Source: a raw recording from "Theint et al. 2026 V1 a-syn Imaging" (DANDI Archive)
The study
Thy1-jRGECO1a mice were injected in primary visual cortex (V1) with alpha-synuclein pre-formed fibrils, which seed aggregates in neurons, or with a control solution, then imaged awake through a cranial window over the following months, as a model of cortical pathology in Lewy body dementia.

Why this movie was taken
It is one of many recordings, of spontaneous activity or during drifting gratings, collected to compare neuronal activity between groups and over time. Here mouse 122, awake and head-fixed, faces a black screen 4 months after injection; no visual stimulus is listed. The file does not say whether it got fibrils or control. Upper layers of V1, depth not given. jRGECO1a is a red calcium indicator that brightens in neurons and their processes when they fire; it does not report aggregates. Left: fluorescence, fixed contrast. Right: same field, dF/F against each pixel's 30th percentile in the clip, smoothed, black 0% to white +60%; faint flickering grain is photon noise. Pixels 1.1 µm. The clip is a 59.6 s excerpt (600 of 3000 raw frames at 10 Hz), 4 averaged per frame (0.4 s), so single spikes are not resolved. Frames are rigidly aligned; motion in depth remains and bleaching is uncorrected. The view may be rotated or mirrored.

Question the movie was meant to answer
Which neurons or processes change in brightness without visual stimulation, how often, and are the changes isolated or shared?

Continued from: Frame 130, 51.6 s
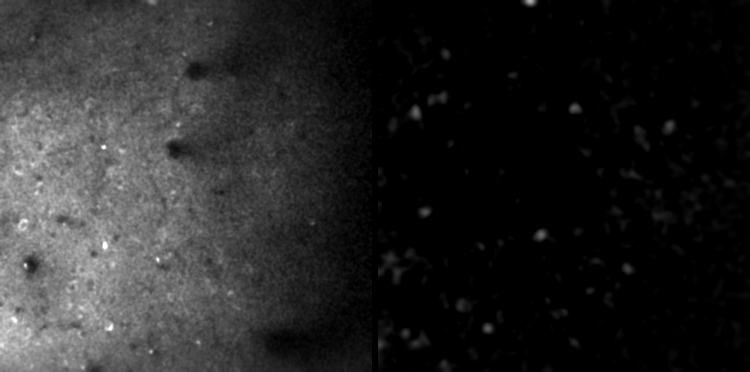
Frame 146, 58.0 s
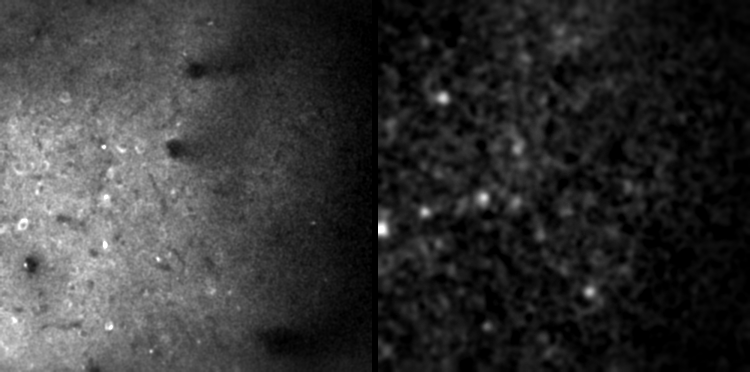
The network leaves its quiet state through small, staggered bursts and ends in a broader co-active phase. From 52.8 to 54.8 s neuropil recovers modestly while changing sets of somata rise, including an upper soma near the edge that flares at 54.4 s. A lower edge soma flares at 55.2 s and is largely over by 55.6 s, the strongest short burst before the late rise. Neuropil eases at 56.0 s, then climbs until it is raised over much of the field at 58.0 s, probably as shared synaptic drive returns.

The clearest repeated firing is in a compact lower body: raised at 53.6 s, weaker at 54.8 s, absent at 56.0 s, strong at 56.8 s and gone by 58.0 s. The bright spot touching it stays in view throughout, so calcium entry and clearance explain this better than lost focus.

At 58.0 s an edge soma is strongest, with upper, central and lower somata raised too. The upper one was already raised at 56.8 s and the lower one weakly at 56.0 s, so they did not all start together. The plane is fairly steady through this interval, so refocusing should add little, and two adjacent crisp rings show little or only weak rise.

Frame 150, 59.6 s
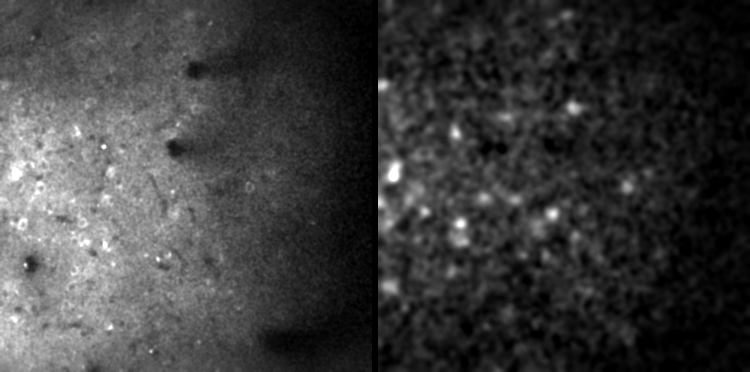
The network drops to a quiet spell, then ends the clip with its neurons and neuropil rising together. Neuropil falls from 58.0 s to a low at 58.8 s. The edge soma from 58.0 s fades over about 1.2 s, slower than jRGECO1a loses calcium, so its firing probably tapered, while the upper one dips and recovers at 58.8 s. A central soma flares at 58.4 s as neuropil falls, a timing that favours local firing.

Neuropil partly recovers at 59.2 s. At 59.6 s it is about 13% above baseline over much of the field with about ten somata, the strongest near the edge and only weakly raised just before. Shared synaptic drive is plausible, but the two adjacent crisp rings vanish, leaving signal below baseline, as rings elsewhere emerge, so a further depth shift contributes. The clip ends before any decay can separate the two.

Overall, somatic activity was mostly sparse and staggered, with repeated bursts in some cells and intermittent neuropil rises joined by at most about ten visible somata. None is a secure population-wide event.

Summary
Excitatory neurons in upper V1 admit calcium when they spike, and jRGECO1a reports this as somatic brightening. Its signal halves in about 0.15 s in Thy1 lines (under anaesthesia, PMC6181368), so rises lasting about a second probably mean continued firing. Without a visual stimulus, recurrent input and behavioural state probably drive most firing; behaviour was not shown.

Activity began with two neighbouring structures raised together (0.0 s), then passed among scattered somata. Neuropil rose and fell repeatedly. The largest rises, 10–20% above baseline, were at 7.6, 18.0–23.2 (with a dip near 20.8), 36.0–36.4, 48.4 and 59.6 s; lows came near 10.0, 38.4, 42.0 and 51.6 s. About ten somata were co-active at 18.8–19.6, 21.6–23.2, 40.4 and 59.6 s. Single somata burst strongly, as at 13.6, 23.2, 37.2 and 45.2 s.

The tissue shifted in depth from about 18.8 to 22 s and from 48.0 s to the end, with smaller shifts probable at 7.6–8.0 and 59.6 s. Some cells left view and others entered, so the last 11 s sample a partly different set. At 48.4 s the neuropil rise decayed within about 2.4 s while the tissue stayed displaced, so depth alone does not explain it.

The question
The movie answers this partly. Scattered somata and small bodies change without visual stimulation, mostly alone or in small groups. Most transients last one to three frames (0.4–1.2 s). Several cells recur, such as the soma between the two vessels at 13.6, 26.0, 32.8 and 37.2 s, but depth motion and a one-minute clip prevent reliable rates.

Diffuse neuropil changes are shared across much of the field. Compact bright spots change less than half as much in proportion, so excitation strength is not the cause. In the steadiest stretch, 24.8–47.2 s, at most 10 of 79 sources were active in one frame, no more than independent timing would give, though more somata tended to be active when neuropil was high. No population-wide burst is secure. Individual processes are not resolved convincingly, and silence on the dim side is uninformative. One animal of unstated treatment cannot show a fibril effect.

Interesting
First, neuropil and somata partly separate: neuropil rises with few active somata at 28.0 and 38.0 s, yet with about ten at 40.4 s. Neuropil may carry long-range axonal or subthreshold dendritic calcium. Confidence is moderate; imaging axons and somata separately, with a calcium-insensitive marker, pupil and running records, would test this.

Second, some partners recur and others change. Two upper neighbours overlapped at 36.4 s and flared together again at 42.4 s, although one of them also fired without the other at 12.8 and 16.8 s. Of the 26.0 s trio, the upper and middle somata recurred 0.4 s apart at 32.8–33.2 s without the lower, and the upper fired without the middle at 37.2 s. This could mean flexible ensembles with local shared input. Confidence is low to moderate; longer volumetric recordings compared with shuffled data, then single-cell stimulation, would test it.

Third, one ring-shaped soma stays bright throughout with little clear transient activity. High expression, sustained calcium or neuronal stress are possible. Some small unchanging bright spots may instead be indicator in lysosomes, known in these mice (PMC6181368). Confidence is high for persistence but low for cause; calcium-lifetime imaging and post hoc phospho-synuclein staining could separate these.

